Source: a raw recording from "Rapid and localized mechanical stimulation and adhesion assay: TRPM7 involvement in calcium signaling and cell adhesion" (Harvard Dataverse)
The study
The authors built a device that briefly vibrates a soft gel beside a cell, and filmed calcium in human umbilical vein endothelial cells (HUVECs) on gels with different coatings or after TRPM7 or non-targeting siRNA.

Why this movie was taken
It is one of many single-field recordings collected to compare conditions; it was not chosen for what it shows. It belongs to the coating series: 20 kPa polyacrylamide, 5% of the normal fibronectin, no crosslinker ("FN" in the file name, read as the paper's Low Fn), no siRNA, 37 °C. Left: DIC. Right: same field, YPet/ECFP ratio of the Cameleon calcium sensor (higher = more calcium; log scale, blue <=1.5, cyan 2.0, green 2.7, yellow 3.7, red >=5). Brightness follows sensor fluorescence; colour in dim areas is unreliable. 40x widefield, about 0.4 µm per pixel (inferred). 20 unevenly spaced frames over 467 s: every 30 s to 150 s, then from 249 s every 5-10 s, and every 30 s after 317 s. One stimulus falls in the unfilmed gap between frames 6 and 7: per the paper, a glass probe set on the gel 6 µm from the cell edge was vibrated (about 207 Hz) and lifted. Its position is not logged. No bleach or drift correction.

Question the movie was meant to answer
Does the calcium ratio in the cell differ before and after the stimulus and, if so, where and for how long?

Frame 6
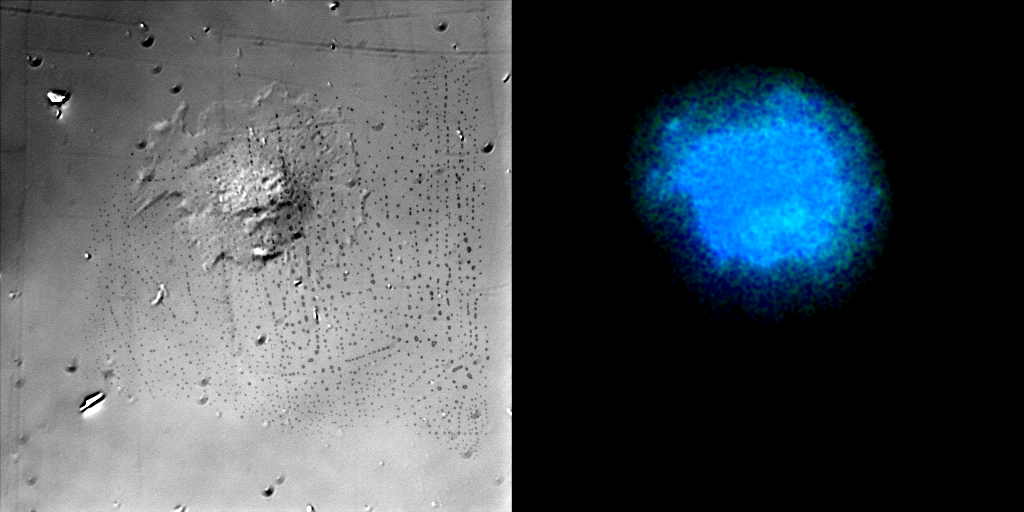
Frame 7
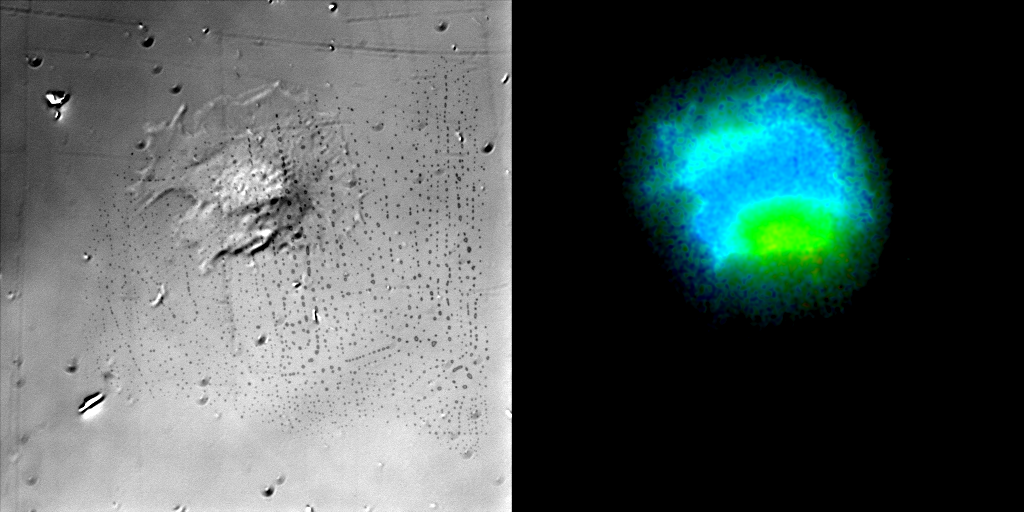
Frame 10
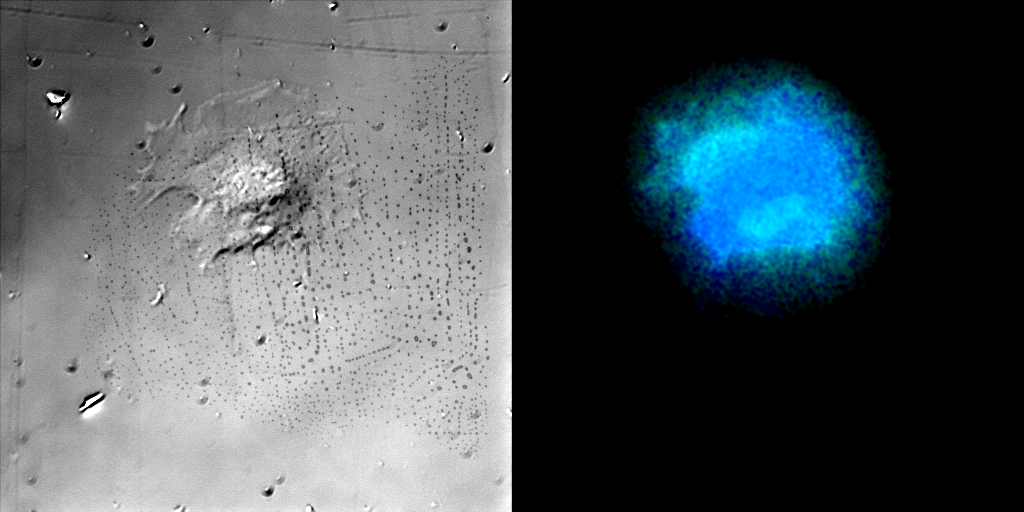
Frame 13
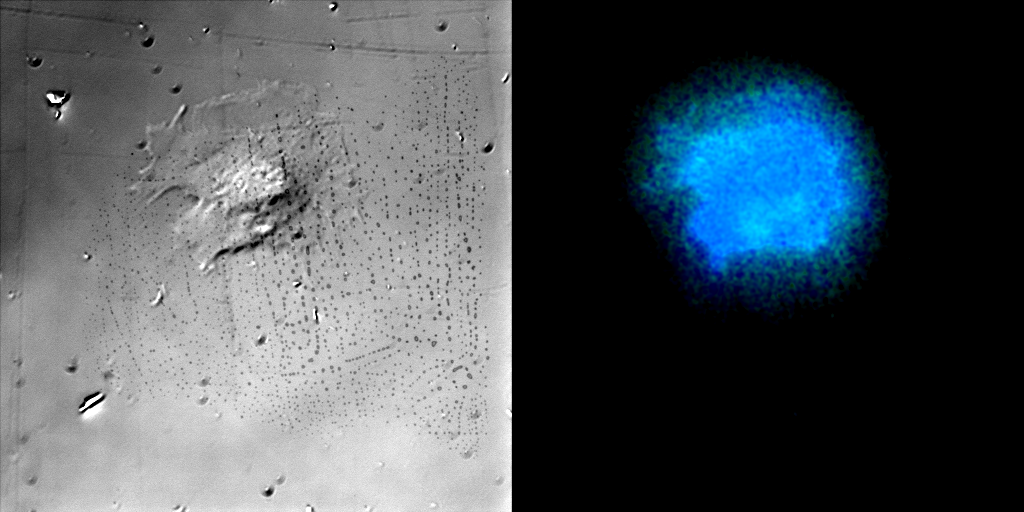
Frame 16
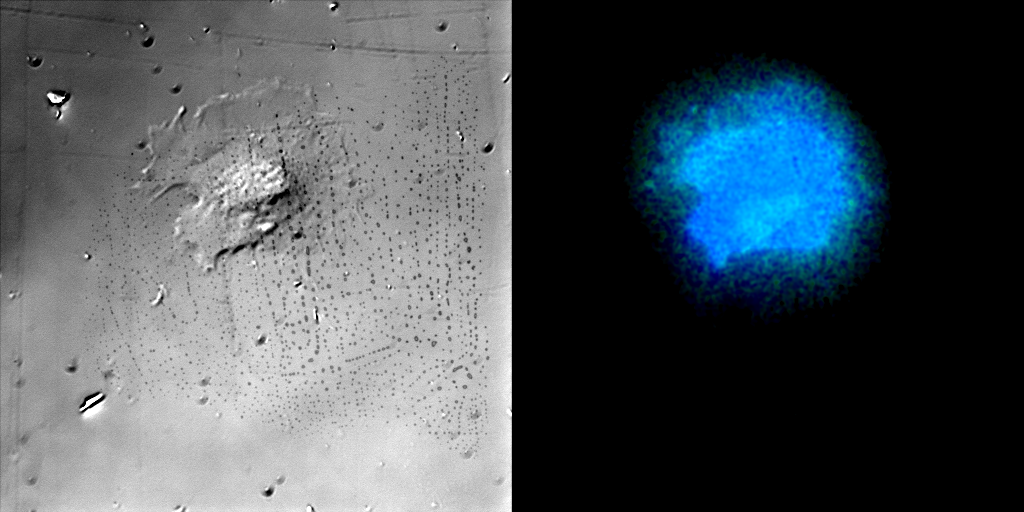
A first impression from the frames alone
One cell fires three calcium signals at three separate sites, with near-rest images between them and the last rivalling the first. Seen: the ratio reaches about 2.9-3.1 near the retracted edge at 249 s real time, about 2.0 on the flank at 307-317 s, and about 3 in the opposite lamella at 407 s, with the body near rest in between. The sites run from the retracting side, past the flank, to the advancing side. Established: IP3-linked oscillations often restart from a preferred site, so a site that changes each time is less usual. Inference: one stimulus may leave the cell excitable, with the first site refractory and others taking over, or tension may be redistributed from edge to edge. Three independent spontaneous events, or waves whose origins fell between images, remain possible.

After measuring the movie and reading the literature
One cell's calcium flares from different edges
After one nearby vibration, a blood-vessel cell showed a calcium rise at one edge, a weak one on its side a minute later and a strong one at the opposite edge after about two and a half minutes; whether the vibration caused the later two could not be tested, and they may be ordinary local activity.

The test that would decide the cause, sham or unstimulated cells filmed fast and long, cannot be run here. The observation stands; its cause is open.

With the colour scale converted back to ratio, this endothelial cell shows three calcium rises after its single logged stimulus: strong behind the bottom edge at 249 s (1.64 times rest in the hottest 25-px box), small on the left flank at 307-317 s (1.12-1.13 times), and strong in the top lamella at 407 s (1.72 times). Pre-stimulus boxes reach at most 1.06. Drift is at most a quarter pixel and focus is stable. Sites are 122-140 px apart.

Two details need amending. The flank was already a second maximum in the first event and rose again in the third, so the sites are not exclusive. And the last event rivals the first only as sampled: the first peak may lie in the unfilmed gap, and the third is one frame.

The refractory-site version fits poorly, since the flank joined in all three events and a corner in a sister movie re-rose before recovering. The tension version has no support of its own: bottom retraction and top advance preceded the stimulus, and no edge step accompanies the third event.

Strong late events at changed sites occur in 3 of 6 cells: 3 of 4 on low fibronectin, 0 of 2 on other coatings. Local rises before the stimulus are clear in 2 of 6 and weak in a third. I lean towards ordinary spontaneous edge activity, about 50%, against a lasting effect of the stimulus, about 30%.

Several measurements oppose that lean. The three cells with strong late events were silent beforehand. Two of the three early rises are in the very first frame, where light onset or handling could matter, and the other is in a partly dim tail. One recurred at the same place. No early rise was as extensive as the third event. Counted by hand from the listed times, there were no large events in about 860 s before stimulation and three in about 910 s from a minute after imaging resumed, a split expected by chance about one time in seven. Six images 30 s apart can also miss brief transients.

The source paper measures one maximum near the probe and reports no relocated later events. The nearest paper opened, PMC3203865, describes local and global responses in the same preparation; traction-linked flickers (PMC6685976) and front and rear calcium signals in migrating cells (PMC4421034) are known. What is left is a description in 3 of 6 cells and a testable question: do large late events at new sites follow stimulation more often than sham?

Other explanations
1. The stimulus leaves the cell excitable and new sites take over. About 30%. For: large late events in 3 of 6 cells, none before the stimulus. Against: 3 of 6 had none; no sham; the before/after count does not separate them (0 v 3, about 0.14).
2. First site refractory, others taking over. About 4%. Against: the flank joined in all three events; in 04-20 FN C4 the right corner re-rose before recovering (3.20 at 266 s to 4.69 at 296 s). Bottom-site refractoriness was not testable.
3. Tension passed from retracting to advancing edge. About 4%. Against: both motions precede the stimulus and kymographs show no edge step at event 3. Traction was not measured; three points do not make a direction.
4. Waves from one common site, origins missed. About 5%. Event 3 is a single frame, so its true origin is unknown. Event 2 stayed on the flank in both frames that caught it.
5. Artefact of focus, drift, background subtraction or dim-edge colour. About 2%, mostly for event 2.
6. Unlogged second touch of the probe for event 3. About 3%: no probe is seen, imaging timing is unchanged and one stimulus is logged.

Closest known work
Nearest, opened: PMC3203865, same lab, HUVECs, Cameleon and gel vibration. Same: global (80%) and local (20%) responses, dependent on influx, IP3-linked release and actomyosin. Different: no later event at a new site in the passages read. What is left as new is only the description of late events at changed sites, in 3 of 6 cells here.
PMC6685976 (opened by keyword, a check, little relevant text returned; abstract): traction forces evoke local Piezo1 flickers without external force; differs in scale and speed.
PMC4421034 (review, opened by keyword): calcium pulses at the front of migrating cells and calcium linked to rear retraction; no three-site sequence.
PMC5702060 (abstract only): about 65 or more immobile puff sites per HEK cell; small puffs, not large events.
PMC4203723 (title and abstract opening only): prolonged stretch starts calcium oscillations in mesenchymal stem cells; supports the excitable-cell rival.

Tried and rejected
Drift, focus, hue saturation in the main movie and brightness-driven colour: rejected. Event 2 as noise: rejected; 1.12-1.13x in two consecutive frames against at most 1.06x in boxes before the stimulus. Event 2 as only the tail of event 1: rejected; flank falls to 1.02-1.03x at 287-297 s, then 1.12x. Stimulus as the start of bottom retraction: not supported.
Raw-data handling: there is no projection or time averaging, but widefield light sums through the thickness and channels were smoothed (1.5 px) and background-subtracted; these blur sites but would not move a 1.6-1.7x rise across the cell. The channels come through filter changes, so a fast rise can be distorted in size within a frame. Sparse sampling can hide origins, peaks and quiet-looking baselines, and is the main limit. The overview sheet labels frames evenly; real times are used here.
Not possible: sham, unstimulated long recordings, drug tests, traction, probe position. Literature searches for changing endothelial initiation sites gave no direct match.

